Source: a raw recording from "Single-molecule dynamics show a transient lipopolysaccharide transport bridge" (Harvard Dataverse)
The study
The authors fluorescently label one subunit of the machine at a time (LptA, B, C, D or E), which carries LPS from the inner to the outer membrane, and film single molecules in bacteria (inferred to be live Escherichia coli). Fast recordings are for tracking; slower ones, such as this, are for spot lifetimes. Some other recordings involve induced LptC variants or LpxC inhibition.

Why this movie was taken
It is one of several lifetime recordings of labelled LptA, the periplasmic subunit, in untreated cells, collected to measure how long spots last. Grey is labelled LptA (tag and dye unknown). Single-molecule TIRF lights only the cell side next to the coverslip; cell outlines are not shown. 150 consecutive frames, 0.50 s apart, 0 to 74.8 s: the start of a 200 s recording. No stimulus is recorded. The view is a spot-rich 30.7 µm crop, 0.080 µm per pixel, smoothed, static background subtracted, fixed contrast (brightest objects saturate), no bleach or drift correction. Spots are diffraction-limited; they can also vanish by bleaching, blinking or leaving the lit zone, and some may be dye on the glass.

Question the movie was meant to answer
How long do individual LptA spots remain visible, and how do their position and brightness behave over time?

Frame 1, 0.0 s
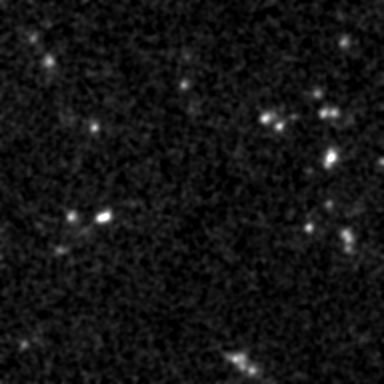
LptA is the periplasmic link in the machine that supplies lipopolysaccharide to the outer membrane of Gram-negative bacteria. From other work, the ATPase LptB2FG extracts LPS from the inner membrane and passes it through LptC onto LptA, whose β-jellyroll fold shields the lipid chains across the periplasm until LptD and LptE insert LPS into the outer leaflet. LptA has no membrane anchor, so it stays put only while docked, and the bridge may assemble and come apart. The movie probes how long that docking lasts, although bleaching can only shorten the apparent lifetime.

At the start, about twenty LptA spots stand out compactly from a dim background. Free periplasmic LptA would probably spread out during an exposure, so these are most likely molecules held in place, perhaps in bridges, though one frame cannot show immobility or exclude dye on the glass. Most spots are single and of modest brightness; a few are much brighter or elongated, suggesting several labelled LptA molecules closer than the optics resolve. Some lie about 1 µm apart, and one chain spans 2–3 µm, close to the length of an E. coli cell, so these may be separate sites on one bacterium.

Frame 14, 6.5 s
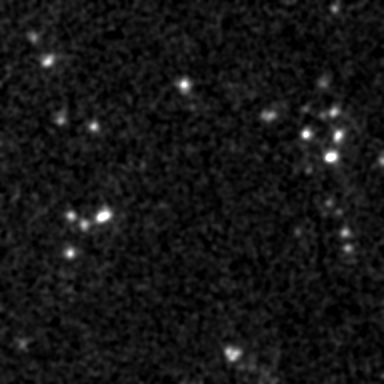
LptA appears to split into a long-held population and one that turns over within seconds. About a dozen spots, including the two brightest, stay within roughly a spot width throughout, which fits LptA docked in bridges anchored at both membranes, although dye on the glass would also hold still.

Elsewhere LptA comes and goes. One isolated spot is seen from 1.0 to 3.0 s and is gone by 4.5 s. The bright close pair breaks up: its lower member lasts to 5.5 s and is missing at 6.5 s, while its partner falls to about half its brightness at 6.0 s and is smeared afterwards, as if LptA there were partly on the move. Near the brightest right-hand spot, one LptA spot appears by 5.5 s and another by 6.5 s. The appearances could be periplasmic LptA docking onto LptC or LptD, and the losses could be undocking, but blinking, bleaching or movement through the lit zone could do the same.

The elongated chain changes shape between frames, so some of its LptA probably shifts or exchanges between sites. A gap in a spot's visibility therefore need not mark the end of a binding event.

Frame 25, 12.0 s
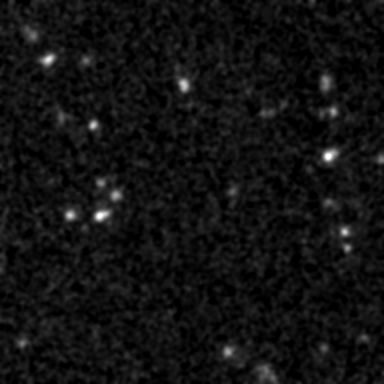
LptA continues to turn over at a subset of sites while other molecules stay docked or stuck. The two LptA spots that had just appeared beside the brightest right-hand spot are brief: one is gone by 7.5 s, the other dims and is gone by 8.5 s, while their bright neighbour holds its place. Such a local loss argues against a general change in focus or illumination and fits short docking, although a single dye bleaching or blinking looks the same.

In the left-hand cluster, the lowest LptA spot fades by 8.5 s, returns at the same place at 11.0 s and is missing again at 12.0 s. This could be one blinking molecule or a site refilled by another LptA. Two new spots join this cluster, one from about 9.0 s and one at 11.5 s, as its middle member disappears.

The diffuse LptA signal near the bottom shifts and changes shape, probably reflecting mobile or exchanging molecules rather than one rigidly anchored bridge.

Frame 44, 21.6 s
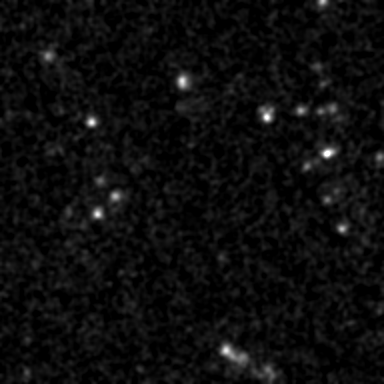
LptA sites now look like small groups of molecules that lose and gain members separately. In the left-hand cluster, the elongated lowest signal resolves into two spots by 13.6 s, about 0.7 µm apart; one is gone by 17.6 s while its partner stays. The bright outer spot holds to 21.1 s and drops out within one frame at 21.6 s, as one LptA leaving or one dye switching off would look. Near the upper left, one site drops in brightness between 15.1 and 17.1 s and stays dimmer, as expected if one of several labelled LptA molecules undocks or bleaches.

Gains occur too: right of centre, a bright LptA spot flanked by fainter signal appears at 21.6 s, where only faint, smeared signal lay before and where the bright pair sat at the start. Fresh docking or the recovery of a dark dye could explain it.

The bottom chain redistributes along a line of roughly 5 µm, probably LptA changing sites along one long cell or two end-to-end cells. Long-lived spots shift together by 0.2–0.3 µm, so the cells or the stage are moving and the spots keep their places relative to one another.

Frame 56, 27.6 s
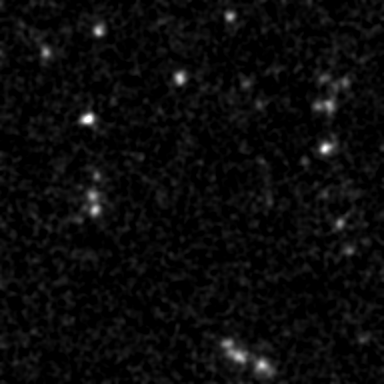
LptA sites keep emptying and refilling, and one loss is abrupt. The bright LptA spot right of centre stays until 24.6 s, then falls within one frame to the faint smear that was there before it, while the brightest right-hand spot nearby persists. One LptA undocking or one dye bleaching is enough to explain this.

In the left-hand cluster, the outer LptA spot missing at 21.6 s is back by 22.1 s, holds to 26.6 s, dims at 27.1 s and is gone at 27.6 s. A gap of one frame at exactly the same place is more likely a dye blink than an exchange of molecules, though quick redocking is not excluded. Its inner neighbour is lost by 23.1 s, and another LptA appears by 24.1 s, about 1.3 µm from the stable lower member.

Elsewhere, a bright spot appears near the upper left at 25.1 s and another close to the top edge at 27.1 s. The upper-left one stays in place while the cells slide by roughly 0.2 µm, so it may be dye on the glass rather than fresh docking. The bottom chain fades at 26.6 s and shows three peaks at 27.6 s, so its occupancy is still changing.

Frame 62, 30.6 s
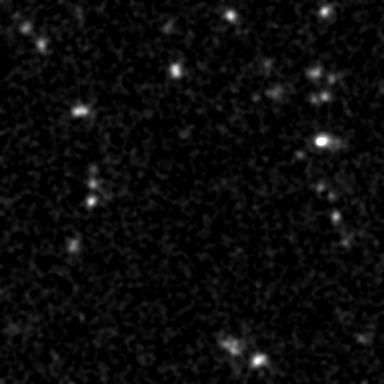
LptA keeps turning over between docking sites along single cells, most clearly in the bottom chain. Its upper end is brightest from 28.1 to 28.6 s and the signal is spread out at 29.1 s. By 29.6 s the lower end has become compact and bright, and it stays so. LptA may have moved along the envelope and been recaptured, but independent loss and docking at the two ends would look the same.

At the bright left-hand site above the cluster, the one-frame brightening at 27.6 s is over by 28.1 s and LptA is back at its usual level. By 30.6 s a second spot sits about 0.5 µm from the first, so this site seems to receive short visits beside a lasting molecule, though a blinking second dye would look alike. The upper-left spot vanishes between 28.6 and 29.1 s, while a new one appears at the upper right and persists.

Most long-lived LptA shifts together by about 0.6 µm, but the spot near the top edge does not, and neither did the upper-left one before it vanished. The cells are therefore moving over the coverslip, and spots left behind are probably dye on glass, which makes their arrivals and losses poor evidence about docking.

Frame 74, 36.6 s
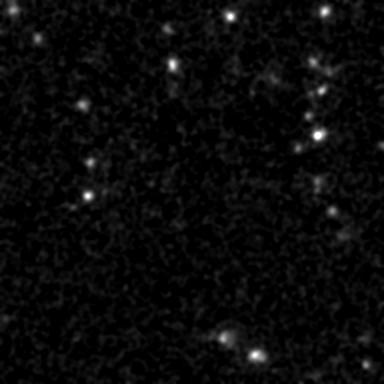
Most docked LptA keeps its place while neighbours come and go. At the bright left-hand site, one member of the elongated pair is lost between 32.6 and 33.6 s and its partner stays to 36.6 s, as expected when a single LptA undocks or a single dye bleaches. In the cluster below, the middle LptA is lost in the last second while its neighbours persist. A separate site at the bottom of this cluster, about 3.5 µm from the outer one that emptied at 27.6 s, is empty at 32.6 s, reoccupied at 35.1–35.6 s and empty again; the outer site itself stays empty. Beside the brightest right-hand spot, a new LptA appears at 35.6 s and remains, probably docking on the same cell.

Most long-lived LptA moves together by almost another 0.6 µm, but the spot near the top edge and the recent upper-right arrival stay put. Such uniform movement suggests the cells are carried together, perhaps by a sliding mount, rather than creeping independently. Both fixed spots may therefore be dye on glass, weakening the upper-right arrival as evidence of docking.

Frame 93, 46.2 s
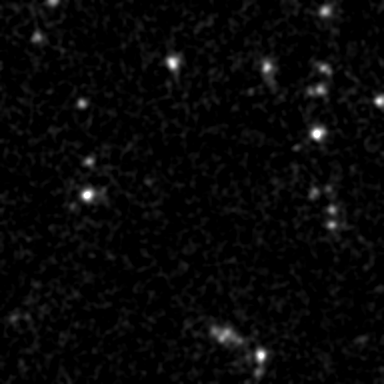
Docked LptA separates more clearly into stable, quickly exchanging and mobile molecules. The brightest right-hand LptA persists throughout, but its upper neighbour fades by 41.2 s and is gone by 43.2 s, as single undocking or bleaching would look. The stable lower member of the left-hand cluster brightens by 38.2 s and stays brighter, probably because a second labelled LptA joined that site.

Right of centre, one LptA spot appears by 38.2 s and holds its place to 46.2 s. Below it, LptA is compact at 37.6–38.2 s, dimmer and about 0.8 µm away at 38.7 s, unresolved at 39.2–39.7 s, smeared over about 1 µm at 40.2–40.7 s, then compact again about 1 µm from its first place until 42.7 s. Jumps and smearing suggest LptA moving along the envelope and being caught for a second or two, better than one blinking dye, although several molecules may be involved. In the bottom chain, the lower end splits into two peaks at 43.2 s, spreads at 44.7 s and is compact again by 46.2 s.

The fixed spot near the top edge vanishes within one frame at 43.7 s after about 16 s. If it is dye on glass, that is probably bleaching, a reminder that long dockings can end artificially.

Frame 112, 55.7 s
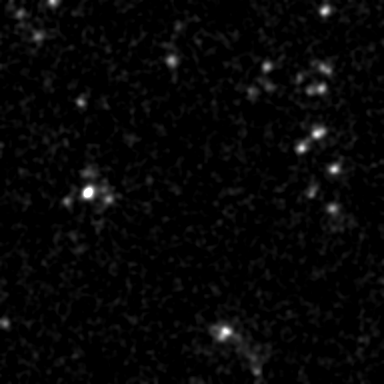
LptA occupancy thins at some long-lived sites while new molecules settle close by. The brightest right-hand site dims between 47.2 and 48.2 s and then holds a lower level, as expected if one of several labelled LptA molecules undocks or bleaches; its long persistence may therefore overstate how long any one molecule stays. About 1.7 µm away, a faint LptA signal becomes bright in a step at 49.7 s and remains, and another spot appears below, in one step at 52.7 s, and stays. Both are probably fresh docking on the same or adjoining cells, although transfer from the dimming site about 1.5 s earlier cannot be excluded for the first.

In the bottom chain, the bright lower end persists to 52.7 s but is lost by 54.2 s, and the upper end becomes compact and bright by 55.7 s. This again fits either relocation or independent exchange. Around the steady left-hand core, faint neighbours change within seconds. An isolated LptA spot, faint for about a second, is bright in the single frame at 54.2 s and absent by 55.7 s: a very short visit or a dye blink.

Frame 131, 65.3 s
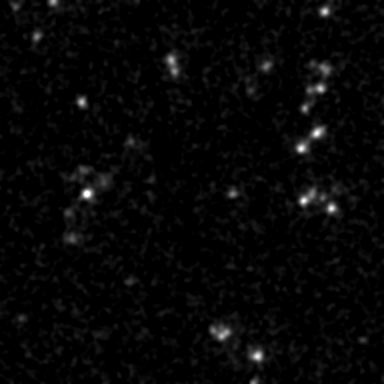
LptA docks and leaves independently at neighbouring sites while long-held molecules persist. On the right, the close LptA pair keeps its place and brightness throughout. The bright spot below it, which arrived at 52.7 s, is steady to 61.7 s and gone one frame later. A level plateau of about 9 s with one step on and one step off is what a single LptA, or a single dye, would give. Just above the pair, LptA appears in one step at 59.7 s and stays with brief dips; lower down, another site becomes compact and bright by 63.8 s. Both are probably fresh docking.

Near the top centre, a second LptA settles about 1 µm from a lasting one by 57.2 s and remains to 65.3 s. The bright left-hand core dims after 57.2 s but survives, while a spot below it is bright at 62.2–63.8 s and largely gone by 65.3 s.

In the bottom chain, the lower end becomes compact and bright by 65.3 s while the upper end stays occupied as several small peaks. That weakens simple end-to-end relocation as the explanation and favours independent exchange. Lasting spots barely shift, so drift does not explain these changes.

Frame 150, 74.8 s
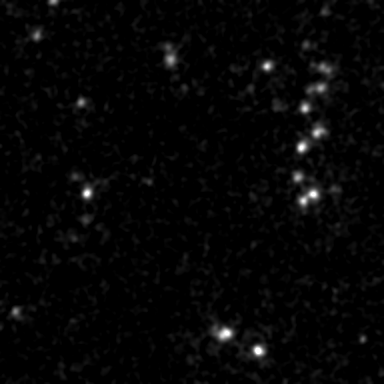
LptA keeps the same two-sided behaviour to the end of the clip: some molecules hold for tens of seconds while nearby sites gain and lose LptA within seconds. The right-hand pair stays docked, and below it LptA strengthens into a second close pair about 0.9 µm apart. Another LptA settles just above that pair by 68.3 s and remains, while the neighbouring lower site fades, probably by undocking or bleaching.

Near the top centre, the LptA that arrived by 57.2 s is gone by 67.3 s, a visible stay of roughly 10 s. An isolated spot is dark at 66.8–69.8 s, returns at 70.3 s, is bright from 70.8 s and is gone again by 74.8 s. It lit up at this same point on the glass around 12–13 s and 62.7–65.8 s, although the cells have slid about 2 µm since the first time, so it is probably blinking or re-adsorbing dye rather than LptA redocking in a cell. The left-hand core elongates and brightens from 68.3 s, then returns to a smaller spot, as if a second LptA visited.

Both ends of the bottom chain are compact and bright at 74.8 s, so one molecule shuttling cannot explain them. Lifetimes therefore look mixed, though dye loss still limits the longest.

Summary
LptA is the soluble periplasmic link that, from other work, joins LptC at the inner membrane to LptD at the outer membrane so that LPS can cross between them (PMC8727689). In this movie, compact LptA spots probably mark held molecules, but LPS flow and the partners are not visible. About twenty spots were present at 0 s, and by 6.5 s stable and short-lived spots coexisted while one bright pair broke up. From 12 to 27 s, LptA left and reappeared at neighbouring sites, and one bright spot right of centre, present from 21.6 s, was lost within a frame after 24.6 s. Most long-lived spots shared a shift, about 2.3 µm in all and mostly between about 22 and 37 s, while a few bright spots did not move at all; the cells were therefore carried over the coverslip, and the fixed spots are probably dye on glass. At 38–43 s some LptA right of centre was mobile, jumping and smearing over about 1 µm. Between 47 and 53 s the brightest right-hand site dimmed while new LptA settled nearby. By 74.8 s the close upper-right pair still held and both ends of the bottom chain were bright. No stimulus was recorded, so this is probably steady exchange.

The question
The movie answers this partly. Spot lifetimes looked mixed: some LptA lasted a few seconds or less (1.0–3.0 s, or bright only at 54.2 s), two arrivals stayed roughly 10 s (52.7–61.7 s, and about 57 to 67 s), and several sites remained occupied from 0 to 74.8 s. Lasting spots kept their relative positions apart from the shared shift. Brightness often changed in steps, including a drop by about half near 16 s at the upper-left site, a dimming at 47.2–48.2 s, and a single on-step and off-step at 52.7 and 62.2 s, as expected when one of a few dyes bleaches or one LptA leaves. The movie cannot give true binding times: bleaching, blinking, refilling and dye on glass are unresolved, and the longest lifetimes exceed the clip. Spots that stayed behind when the cells moved show the problem: one lasted about 16 s and ended in one frame, and another came back twice at one point on the glass, so such spots should be left out of the lifetimes.

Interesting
1. LptA returned to the same 1–2 µm stretch of what is probably one cell right of centre in three bouts (0–5.5, 21.6–24.6 and 37.6–42.7 s), with faint smeared signal between them. Partly assembled machines may wait there for a new LptA. Confidence is low to moderate, since blinking could look the same: the outer left-hand spot was missing for a single frame at 21.6 s before its final loss at 27.6 s, and an isolated spot fixed to the glass also returned. Two-colour imaging with LptD or LptC, plus blinking measured in fixed cells, would test it.

2. The close upper-right pair kept a spacing of roughly 0.85 µm and was visible in nearly every frame from 0 to 74.8 s while shifting with other spots. Docking sites may be fixed within the envelope by LptD: in other work LptD forms clusters and outer-membrane proteins and LPS are immobile (PMC11912417), and an inner-membrane protein bridged to an outer-membrane protein takes on its restricted mobility (PMC5852019). I am sure of the spacing, but not of the cause or of continuous occupancy by the same molecules. Cell outlines and LptD tracking would help.

3. Spots were about as plentiful at the end as at the start (about 25, dipping to 20 in mid-clip, then 24) even though the diffuse background faded steadily. Unbleached LptA from outside the lit zone may replace lost molecules, although dark dyes may recover. Confidence is low, because in another LptA recording the count fell from about 27 to 18. Varying laser dose and frame interval, or bleaching one patch and watching recovery, would separate these.

